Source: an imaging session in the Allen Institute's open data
# In a resting mouse, inhibitory cells in visual cortex come to answer missing pictures over a quarter of an hour

A mouse sat in front of a picture that flashed every three-quarters of a second. Now and then a flash was left out. For the first ten minutes, almost none of the recorded inhibitory neurons in its primary visual cortex rose to these gaps while it sat still: 9 of 597. After fifteen minutes, 346 did. Over the same stretch, their response to a change of picture fell by nearly half.

The mouse earned almost nothing. It was meant to lick when the picture changed, and it almost never did. It sat still for most of the hour, apart from two long runs. The session therefore shows how cortical inhibition varies with time and bodily state when reward and decision are nearly absent.

## The circuit and the experiment

Cortical inhibition comes from several families of cells. Parvalbumin cells restrain the cell bodies of excitatory neurons, and somatostatin cells restrain their dendrites. VIP cells, named for a peptide they make, mainly inhibit somatostatin cells and are inhibited by them in return. Layer 1 holds further types that spread slow inhibition near the surface.

In this six-month-old male, all these families were targeted with the calcium indicator jGCaMP8s. Two-photon imaging followed 597 cell bodies in eight planes, 36 to 323 micrometres deep, in a column 400 micrometres wide, about 9.5 times a second. The families cannot be told apart here, so any name attached to a group is a guess. Responses are given as percentages of baseline fluorescence, with standard errors across trials. Shading in the figures marks pictures on the screen, and a dashed box marks a missing one.

Eight natural pictures were shown for 250 milliseconds at a time, separated by 500 milliseconds of blank grey. One picture repeated until another replaced it, typically after nine seconds. The hour held 348 changes and 167 omitted flashes. Five blank minutes came before and after it, and a repeated 30-second film closed the session. At this stage of the protocol the pictures are the animal's second set, recently introduced but probably seen on an earlier day.

The mouse caught 6 of 343 changes on which it could have earned water. Five free drops at the start drew only two licks, so either it had little interest in water or some licks went unrecorded. It ran from minute 21 to 28 and from minute 36 to 45, at about 11 centimetres a second, and again through the film. It was not wholly oblivious: while running, it slowed by 0.8 centimetres a second after changes that drew no lick.

## 1. The response to a missing picture emerges within the session

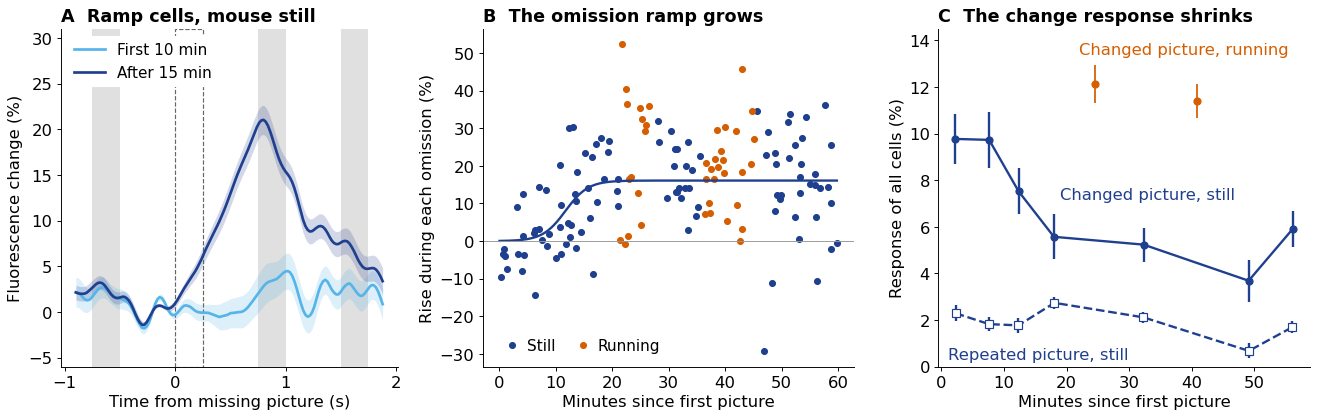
In the still mouse, the 20 omissions of the first ten minutes mostly let the calcium from the last flash fade. The population fell by 5.9%, with 160 cells falling reliably and 9 rising. In the 68 still omissions after minute 15, the population rose by 7.5%, with 346 cells rising and 63 falling. Having more trials does not explain the difference, since sets of 20 late omissions typically revealed 188 rising cells.

The clearest case is a group of 137 cells, called ramp cells here, which climb through an omission until the next picture cuts them off. They are defined by their behaviour during running, so their history at rest is an independent test. Their rise grew from 0.2 ± 1.7% early to 16.0 ± 1.4% late (panel A). It reached half its final size at about 12 minutes, with a plausible range of 9 to 15, after some 900 flashes. It then held for the rest of the hour (panel B). It did not depend detectably on which picture was missing.

Most of this growth belonged to the whole network. In all, 93% of cells shifted upward. Ramp cells gained 16 percentage points, the other cells about 13 and the surrounding mesh of inhibitory fibres 12. Ramp cells already stood 8 points above the rest in the early omissions, and 11 points above in the late ones. What emerged was chiefly a shared swell, added to differences between cells that were there from the start.

Movement does not account for the growth, which was just as large when the wheel was entirely motionless. Late omissions that resembled the early ones in background activity still gave a 14% rise in ramp cells. State may still contribute. Seven early omissions that fell near fidgets gave a 7% rise, and no pupil record was available to reveal quieter changes in arousal.

Other work found that VIP cells ramp during omissions of familiar pictures and hardly at all with novel ones (Garrett and colleagues, eLife, 2020). One guess is therefore that a half-learned picture set must become familiar again each day. But the growth here was too widespread to be peculiar to VIP cells. Electrical recordings in this task also show omission firing growing gradually through a session, yet find steeper ramps for novel pictures (Nitzan and Buzsáki, Science Advances, 2025). Growth need not mean familiarity.

## 2. The response to change shrinks over the same minutes

In the still mouse, a changed picture raised the population by 9.8 ± 0.8% in the first ten minutes and by 5.3 ± 0.4% after minute 15 (panel C above). The decline appeared in 83% of cells. Average responses to a repeated picture changed little, at 2.0% and 1.9%, which argues against fading of the indicator or loss of focus. What wore off was mainly the extra response to a picture that had not been seen for a while.

The two slow changes were only loosely linked within single neurons. The cells that gained most at omissions were slightly more likely to lose most at changes, with a correlation of about −0.2, though noise will have weakened this figure. The cells had not lost the ability to respond strongly, because changes during the later runs evoked 11 to 12%.

A plausible mechanism is a slow, picture-specific weakening of the excitatory input that these cells share. If that input also recruits the inhibition that holds the network down between flashes, one process could produce both changes. The shared timing fits this idea but does not prove it.

## 3. Ramp cells prefer a blank screen

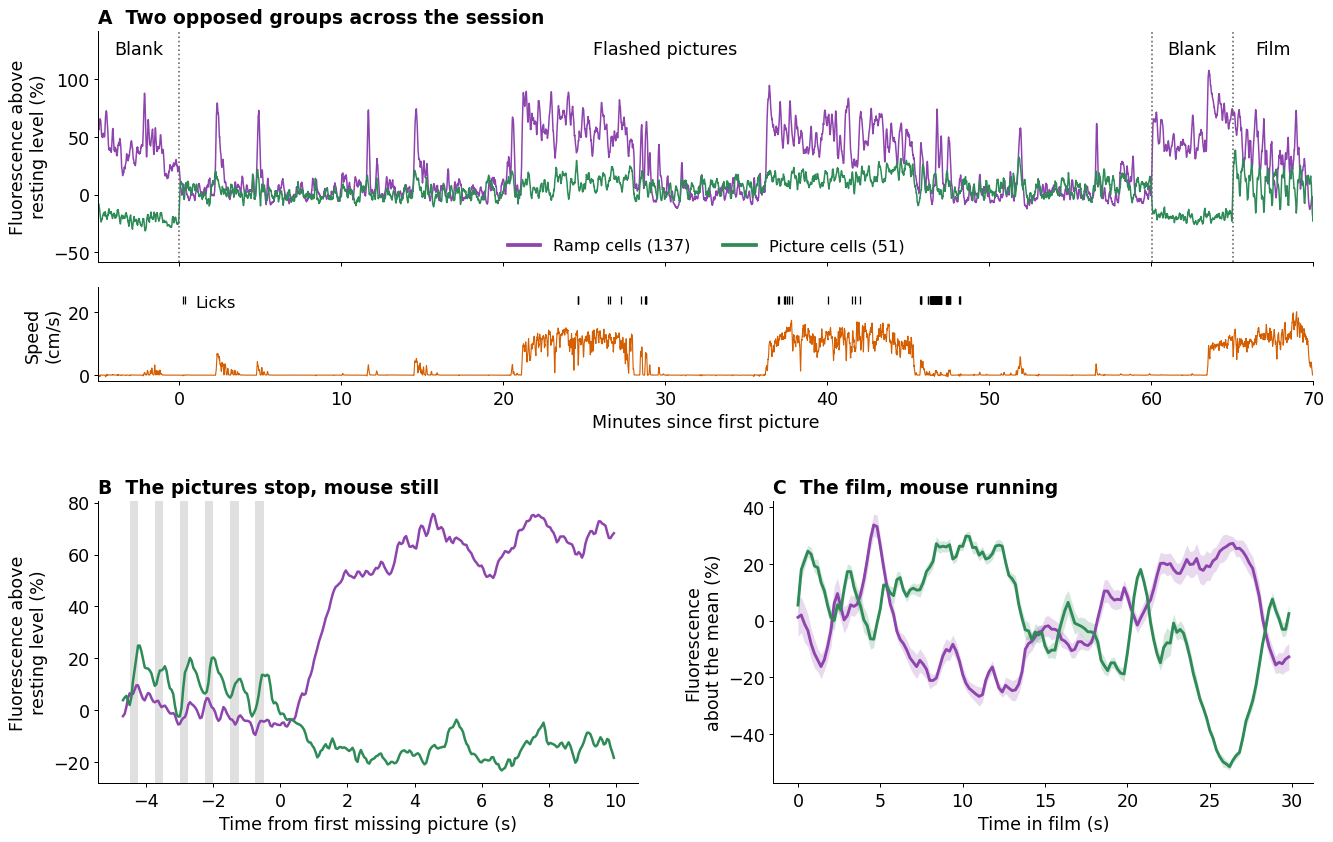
A rise at an omission can look like a signal that a prediction has failed. The blank periods suggest something simpler. Ramp cells were active before any picture had appeared, and dropped by 21% when the flashes began (panel A). When the flashes ended for good, they began what looked like an ordinary omission ramp and kept climbing, to 55% within two to three seconds (panel B). They averaged 46% above their former level from half a minute to three minutes later, with the mouse still. That is nearly as much as the 53% that running gave them.

A late omission thus shows roughly the first third of a return to these cells' blank-screen level. Across all cells, the response to omissions predicted the lasting response to the blank screen, with a correlation of 0.63. The rise after the last flash happened only once, however, and may include a jolt of arousal. Most of the network joined in, with unclassified cells rising by about 30% before settling near 13%.

The preference for blankness does not by itself explain why omission responses grew. Cells that had been indifferent to the opening blank gained 13 points at omissions, nearly as much as the 16 gained by cells that preferred it. The ramp cells' step was also twice as large at the end of the hour as at the start. Their escape from suppression may have become faster, larger or both.

A smaller group did the opposite of the ramp cells. These 51 picture cells fell during omissions in both stillness and running. They rose by 30% when the flashes began and fell by 29% when they ended. The two groups also favoured different depths. Ramp cells made up 32% of cells in the top 116 micrometres and 17% below. Picture cells made up 4% of the shallow cells and 17% of those at 273 micrometres or deeper.

The opposition carried over to the film, which played no part in defining either group. Their time courses were near mirror images, with a correlation of −0.76 that running speed did not explain (panel C). Before the glow of surrounding fibres is removed, the figure is a weaker −0.31. The opposition is not universal either: from flash to flash in the still mouse, the two groups tended to drift up and down together.

VIP and somatostatin cells are known to prefer low and high contrast respectively, and their mutual inhibition is thought to set cortical gain (Millman and colleagues, eLife, 2020). The ramp cells plausibly include VIP and layer 1 cells, and the picture cells somatostatin cells. Opposite inputs to two unconnected groups would look the same, though.

## 4. In the still mouse, inhibition rebounds after each picture

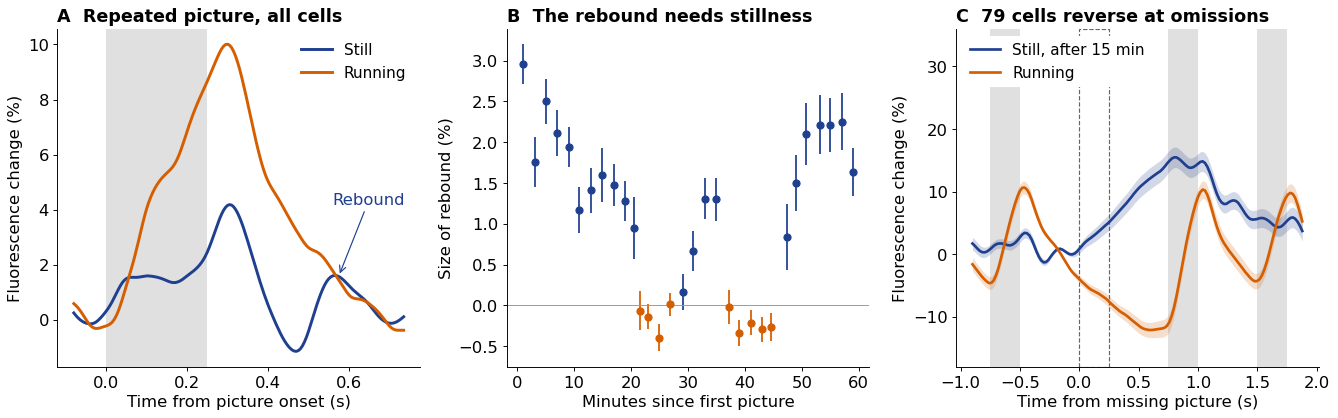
Stillness and running gave the same flash two different shapes (panel A). During running, the population began to rise within about 50 milliseconds, peaked at 0.30 seconds and decayed smoothly. During stillness, it made a small early step, peaked at 0.30 seconds, and dropped below its starting level at 0.47 seconds. It then rose again to a peak at 0.57 seconds, when the screen had been blank for about 0.3 seconds. The spacing of the peaks corresponds to about four cycles a second.

This rebound was small, 1.7% above the troughs on either side, but widespread. It was reliable in 385 cells during stillness, or 298 with the number of flashes matched to running, and in only 2 cells during running. It appeared at every depth and after all eight pictures, and grew to 2.9% after a change. It was absent when the flash was omitted, so each picture sets it off afresh.

The rebound shrank from 2.3% in the first ten minutes to 1.3% in the next ten, a hint that state was shifting while the omission response grew. It then vanished in both runs and took several minutes to recover after each (panel B). By the last ten minutes it was back to 2.1%, while the omission ramp remained at 16%. By this one marker, the cortex returned to its opening state without losing its new response to omissions.

Familiar stimuli are known to evoke oscillations near five cycles a second in mouse visual cortex (Gao, Lim and Chubykin, Journal of Neuroscience, 2021). That paper describes them as larger in immobile mice but still strong during movement, whereas the rebound here disappeared completely. It may be a brief form of the same rhythm, perhaps a loop between thalamus and cortex that rings when arousal is low. But there is only one clear extra peak, and the first comes just 50 milliseconds after the picture ends, so both could be responses to the picture turning off.

## 5. Running changes which cells answer an omission

Running raised the activity of 415 cells by more than 5% in both bouts and lowered it in 40. Each cell did much the same thing in the two runs, with a correlation of 0.94. The response to a repeated picture more than tripled, from 1.9% to 6.3%. Most of this increase was unselective. Every picture gained three to five percentage points, while the part of the response that distinguishes pictures grew only 1.3-fold. Broad recruitment of inhibitory cells by running during visual stimulation is well known (Pakan and colleagues, eLife, 2016).

The surprise is that running made the omission response less widespread. Only 137 cells rose during the 39 running omissions, against about 280 for the same number of late still ones, and 203 fell. In 79 cells the fluorescence reversed: it rose by 12% during omissions in stillness and fell by 12% in running (panel C above). Just one cell reversed the other way. The reversal held in trials not used to pick the cells. Four-fifths of these cells lay below the three shallowest planes, against three-fifths of all cells.

The fall is mostly calcium fading from the previous flash. The inferred firing of these cells more than doubled during still omissions, and stayed near its between-flash level during running ones. Running removed their answer to an omission, with little sign that it actively suppressed them.

There seem to be two omission responses. One belongs to the ramp cells and survives a change of state. The other is the broad swell that emerged over the first quarter of an hour, and it is largely confined to stillness. A guess is that each flash leaves the resting network suppressed, and that many cells recover together when a flash is skipped. During running, the same cells are strongly driven by the flashes and simply lose that drive.

## 6. Fast adaptation is complete after one flash

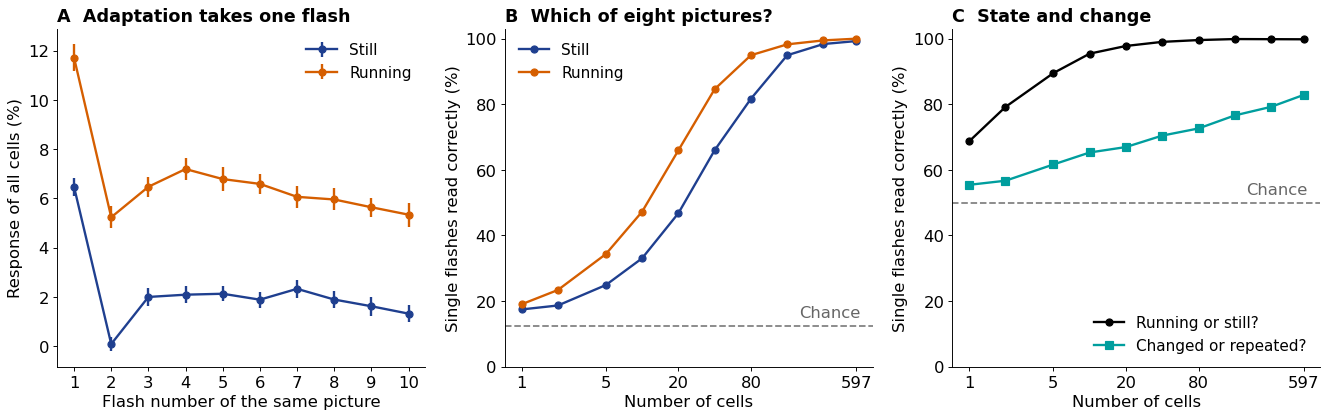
In the still mouse, the first flash of a new picture evoked 6.5%, the second 0.1% and the third 2.0%, with little change thereafter (panel A). During running the sequence was 11.7%, 5.2% and 6.5%. The preference for the first flash was almost one-sided. In stillness, 393 cells responded more to a picture when it was new than when it was repeated, and 2 responded less.

The deep dip on the second flash is partly an effect of the indicator, because that response rides on the decay of the first. Estimates of the underlying firing give a milder picture, with the second response at half of the first and later ones at about 60%.

The circuit thus changes on two clocks: one flash to discount a repetition, and roughly a quarter of an hour to halve its response to a change. Depression of recently used excitatory synapses is a likely cause of the fast one. It plainly needs no decision to act, as nearly all these changes went unanswered.

## 7. Broadly tuned cells carry both picture and state

Activity looked mostly like a continuously varying level. The median cell produced about 0.7 inferred calcium events a second in stillness and 1.4 in running. Events were small, typically 7% against a frame-to-frame noise of 16%, so they cannot be counted as spikes and do not reveal how often a cell fell silent.

Tuning was broad but real. In stillness 338 cells distinguished among the pictures, and typically three of the eight drove such a cell to more than half its best response. On a sparseness scale from 0, for equal responses, to 1, for a single effective picture, tuned cells scored 0.45 in stillness and 0.22 in running.

Despite the broader tuning, running made pictures easier to read. On held-out flashes of a repeating picture, 20 random cells identified it 47% of the time in stillness and 66% in running, against a chance level of 12.5% (panel B). Eighty cells reached 82% and 95%, and the full population 99% or more. Running therefore cut the number of cells needed by 40 to 50%. Weaker shared fluctuations may help, since the mean correlation between pairs of cells fell from about 0.19 to 0.14. Forty picture cells, strong responders by definition, read repeating pictures at 98%, and forty ramp cells at 52%.

These figures benefit from calcium left by earlier flashes of the same picture. From inferred firing during the flash alone, the full population scored about 80% in stillness and 93% in running. Its rise to the stronger first flash identified a new picture 95% of the time.

State was far cheaper to read. Five random cells told running from stillness about 90% of the time, and ten reached 95%, even when tested on the other half of the session (panel C). Whether the picture had just changed was harder, at 67% with 20 cells and 83% with all of them. Such a code is what one would expect if each cell pools many nearby excitatory neurons, with a modest bias towards some, and also receives a strong common signal of arousal.

## What this session adds

In this one mouse, inhibitory cells carried ample information about pictures and changes that the animal rarely acted on. Their response to an omission depended on how long the pictures had been running and on whether the animal was moving. Averaged over the hour, it would blend an early fall, a later broad rise and a narrower rise during running. The ramp cells' rise is most simply read as a release from suppression by pictures. What grew over the first quarter of an hour was mainly a swell shared across the resting network. It could reflect learning about these particular pictures, settling into any long train of flashes, or a quiet shift in arousal. Deciding would take a pupil record and a switch of picture sets in mid-session.

